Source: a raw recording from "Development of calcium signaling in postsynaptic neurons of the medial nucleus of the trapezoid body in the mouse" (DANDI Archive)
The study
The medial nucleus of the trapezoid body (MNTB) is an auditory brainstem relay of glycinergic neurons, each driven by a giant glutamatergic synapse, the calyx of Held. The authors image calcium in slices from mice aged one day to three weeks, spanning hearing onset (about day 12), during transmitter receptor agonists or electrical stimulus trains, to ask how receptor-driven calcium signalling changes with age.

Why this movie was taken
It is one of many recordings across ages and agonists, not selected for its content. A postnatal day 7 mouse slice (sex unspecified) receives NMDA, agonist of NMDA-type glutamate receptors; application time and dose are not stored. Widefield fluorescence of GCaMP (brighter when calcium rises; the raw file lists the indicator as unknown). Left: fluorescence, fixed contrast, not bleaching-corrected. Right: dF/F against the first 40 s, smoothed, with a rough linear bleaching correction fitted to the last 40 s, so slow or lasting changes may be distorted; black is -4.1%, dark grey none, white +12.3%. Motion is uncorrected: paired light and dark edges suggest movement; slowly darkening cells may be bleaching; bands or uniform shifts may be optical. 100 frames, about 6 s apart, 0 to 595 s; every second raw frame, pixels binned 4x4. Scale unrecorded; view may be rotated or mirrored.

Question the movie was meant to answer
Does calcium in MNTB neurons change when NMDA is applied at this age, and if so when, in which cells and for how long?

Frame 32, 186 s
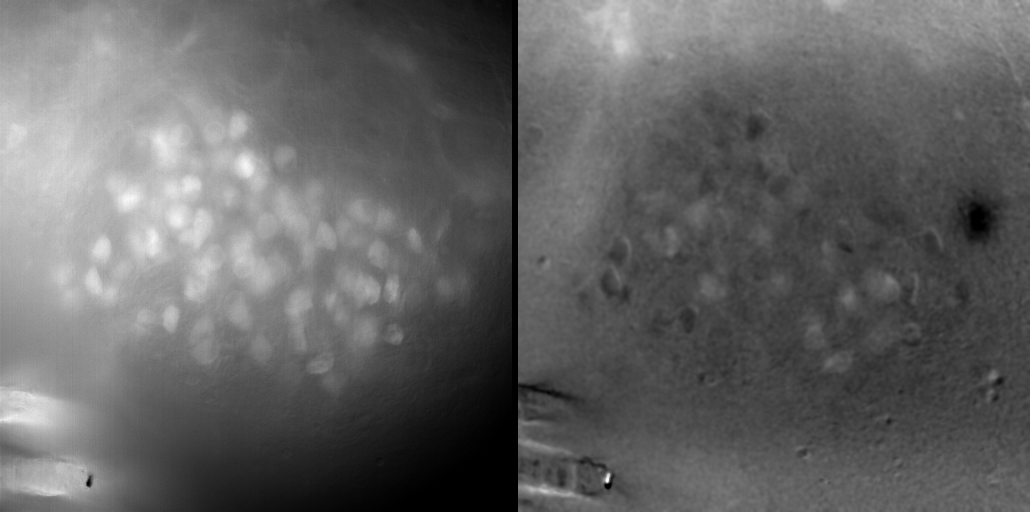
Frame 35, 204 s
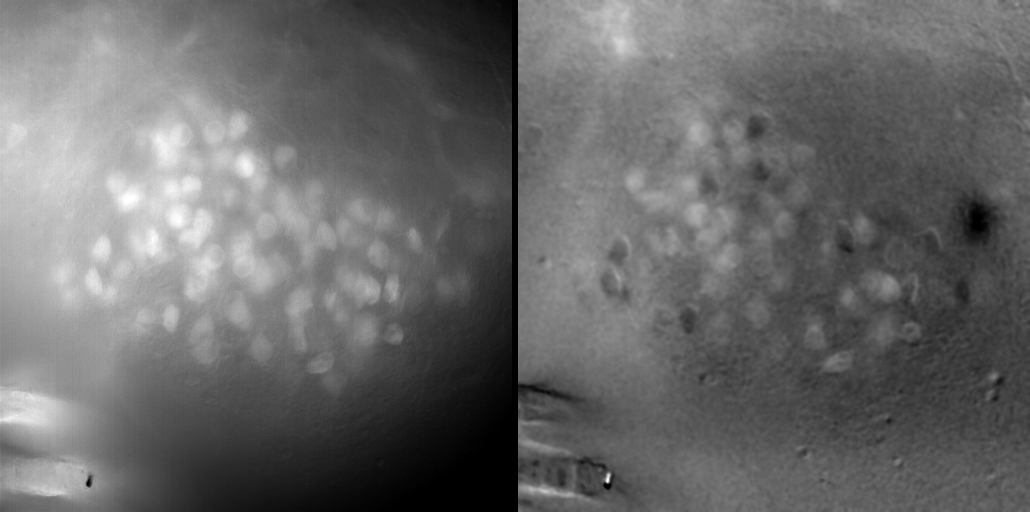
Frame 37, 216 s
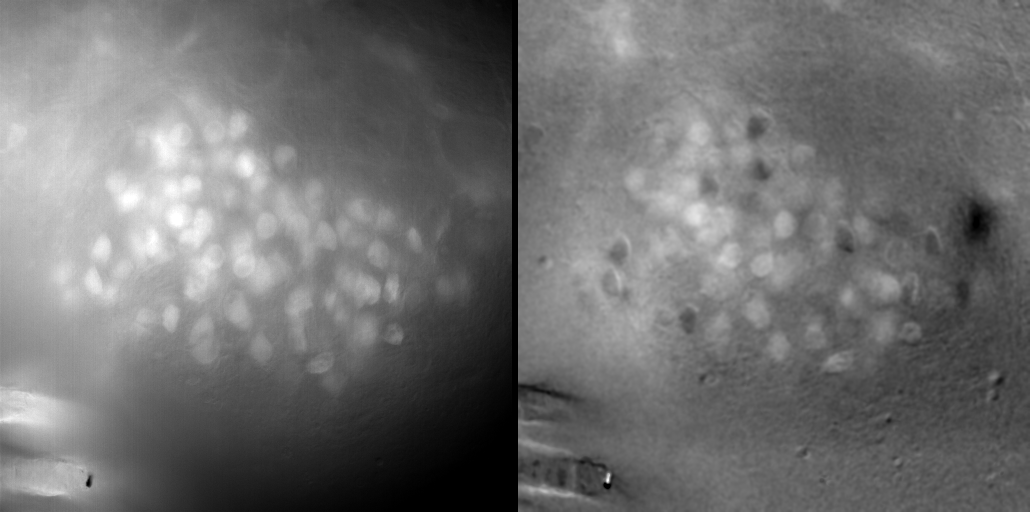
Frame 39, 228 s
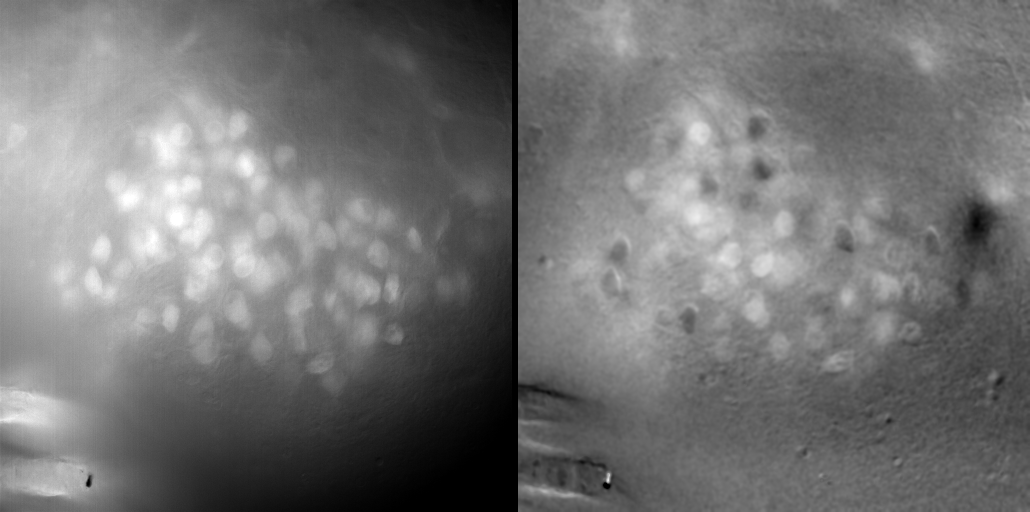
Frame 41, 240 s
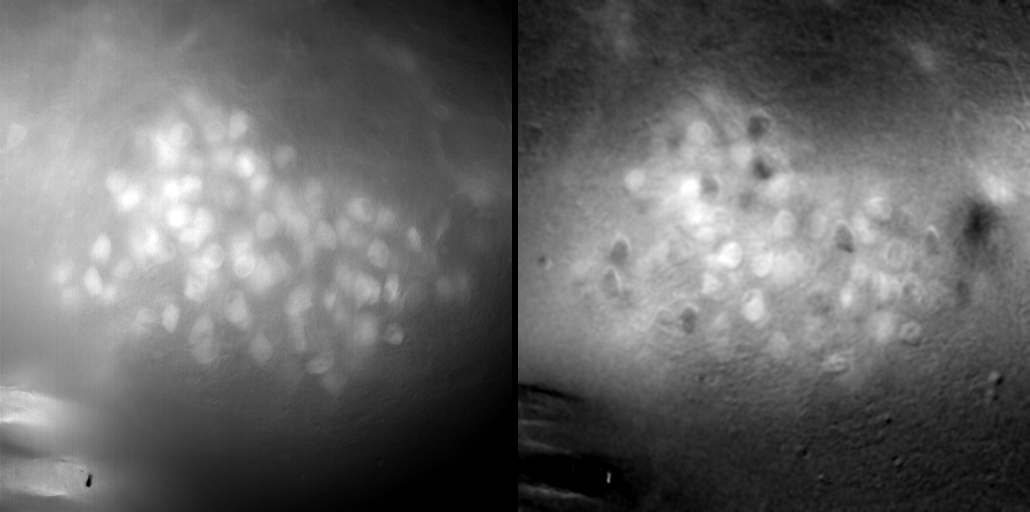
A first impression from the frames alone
Neighbouring MNTB neurons rise abruptly at different times during one NMDA application. Seen: individual somata go from faint to filled within about one to two frames (6 to 12 s), but recruitment spreads from about 180 s to beyond 250 s. Adjacent cells change in opposite directions, for example at 216 to 228 s. Known: magnesium block makes NMDA receptor current depend on voltage and can make it regenerative. Inference: each neuron may cross its own unblock or spiking threshold, so a slowly rising drug concentration becomes staggered single-cell steps. Smooth drug build-up acting on receptors alone would predict more graded curves. The background does not describe such asynchrony.

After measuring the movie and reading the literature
NMDA recruits MNTB neurons at staggered times
In one slice from a seven-day-old mouse, 54 measured spots on nerve cells of a hearing relay had their steepest calcium rise under NMDA spread over about two minutes, while 28 spots in one AMPA recording from the same animal rose within about 12 seconds; why they differ was not tested.

The experiments that would identify the mechanism (low magnesium, strychnine, tetrodotoxin, voltage recording, graded dose, tracer dye) cannot be run on these files. What follows establishes timing, not cause.

In a slice from a seven-day-old mouse, NMDA does not switch the measured MNTB somata on together. At 54 of 58 detected sites that passed quality cuts, the steepest rise falls between 174 and 306 s, SD 32 s, and two halves of the same soma usually agree to within a frame. One cell jumps alone at 270-282 s. Movement is an unlikely cause: shifts at the steps are at most 0.22 px and the steps fill the soma. The spread is smaller by other measures: 22 s for first onset, and 17-22 s in raw fluorescence, where blurred light shared between cells probably narrows it.

Two parts of the first reading fail. The rises are mostly not one-to-two-frame steps: only 30% of cells gain 60% of their amplitude in 12 s. Neighbours do not move in opposite directions at 216-228 s; 7 sites fell only relative to a rising surround, and 1 raw trace fell. There is no ordered sweep, although close pairs differ by 18 s against 30 s for all pairs, and brighter cells tend to be earlier (rho -0.27).

Staggering repeats clearly in 2 of 4 other NMDA-labelled movies: another P7 animal (34 sites, SD 34 s, with a spatial gradient, R2 0.44) and P14 (66 sites, SD 42 s). It is weak in a movie of uncertain drug label, and P21 has too few responders. In the one AMPA movie from the same subject, 28 sites step between 150 and 162 s. The search window began at about 150 s and at least one cell brightened earlier, so the true spread is somewhat larger, but most cells visibly rise between frames 26 and 28.

I favour cell-specific recruitment thresholds as NMDA builds up, at about 50%. Magnesium was present and AP5 nearly abolished the response, so voltage-dependent unblock is plausible but inferred. A slow drug rise acting on cells of differing sensitivity would also stagger them, and AMPA, far above its EC50, would then look synchronous. The NMDA stock also contained 200 uM glycine, which could shunt these cells. True dips followed by a second rise occur at 15 of 66 P14 sites but only 3 of 54 here.

The source paper averages 8-12 cells and reports amplitude and area; I found no onset timing in the text read, though the Fig. 1G traces may show it. Staggered agonist responses are known in hippocampal neurons (PMC12839610). What remains new is the MNTB case and its contrast with one AMPA recording.

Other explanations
1. Drug access plus differing sensitivity, without regeneration (about 28%). For: median 20-80% rise 42 s; gradient in the other P7 movie (R2 0.44); AMPA far above its EC50 would saturate early in the same front and look synchronous. Against: almost no gradient in the main movie (R2 0.05) and no sharpness relation; a few cells rise in 8-15 s.
2. Glycine in the NMDA stock (200 uM) shunts cells through glycine receptors, and staggered escape sets timing (about 14%, or a contributor). For: AMPA had no stated added glycine; 15/66 P14 sites truly fall and rise again. Against: true dips are rare at P7 (3/54 and 0/34; P5/P7 movie 1/98; AMPA 0/28); no strychnine test; GABA plus glycine gave no calcium rise at P7, which does not test a shunt.
3. Delayed calcium deregulation or swelling (about 5%). For: stochastic timing in cultures; rims appear later. Against: latency of tens of seconds, and global signals decline afterwards.
4. Motion, focus, flicker, optical blur or ring subtraction (about 3% for the staggering as a whole). Against: sub-pixel shifts, centre-filled steps, raw traces also spread, and AMPA measured the same way is tight. Blur and ring subtraction do explain the opposite-direction claim and may explain staged rises.

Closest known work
Nearest opened: PMC12839610 (passages). Hippocampal cultures and slices respond non-simultaneously to KCl, NH4Cl, domoate and glutamate, with delays of tens of seconds, attributed to early GABA release from neurons with calcium-permeable kainate/AMPA receptors. Same: staggered calcium rises to a bath stimulus. Left as new: its occurrence among MNTB neurons under NMDA, and the tight AMPA response in one same-subject movie.
PMC13679670 (opened): the source paper; reports the NMDA and AMPA rises, with single-cell traces by caption; averages cells and reports amplitude and area, not onset timing.
PMC9313431 (opened, passages): stochastic timing of delayed calcium deregulation in cultured cortical neurons; a loss of homeostasis.
PMC10417153 (opened, passages): NMDA calcium responses in cortical cultures and P7-9 slices; no onset asynchrony in the passages seen.
PMC10352111, PMC6982144 (not opened, abstracts): models of all-or-none plateaus and NMDA bistability; plausibility only.
PMC4973988, PMC4114201 (not opened, abstracts): strong glycinergic inhibition of MNTB neurons; rival 2.

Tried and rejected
Whole-field motion (at most 0.1 px) and local motion at steps: rejected as cause. Planar drug front: rejected in the main movie only (R2 0.05; other P7 movie 0.44, P5/P7 0.10, P14 0.03). Depth by sharpness: no relation, weak proxy. Opposite-direction neighbours: rising surround. Two-phase traces: 20/54 after ring subtraction, 3/54 raw.
Step-size matching is thin: steps above 2.5% number 3 in the main movie (SD 32 s), 5 in the other P7 movie (SD 22 s), 19 at P14 (SD 48 s), 17 in AMPA (SD 2.3 s) and 20 in rec_16244255 (SD 6 s).
Detector false positives before/late: main 1/1, other P7 3/3, rec_16244255 5/13, AMPA 2/3, P14 0/0. The late weak group in rec_16244255 may be edge or slow change (not checked), so that movie is not counted as a repeat. The main-movie and AMPA time windows begin at the earliest step found, so the early tail of both is cut; this was noticed last and not rerun.
A check failed on the second movie's spatial fit and was rerun as a check. Display gamma direction was not settled: percentages are approximate.
Processing: 6 s sampling limits timing; widefield blur adds neighbours and deeper cells to each trace, narrowing raw spread and possibly making staged rises. Binning, 8-bit display and dropping every second frame delay no cell relative to another by tens of seconds (inference).

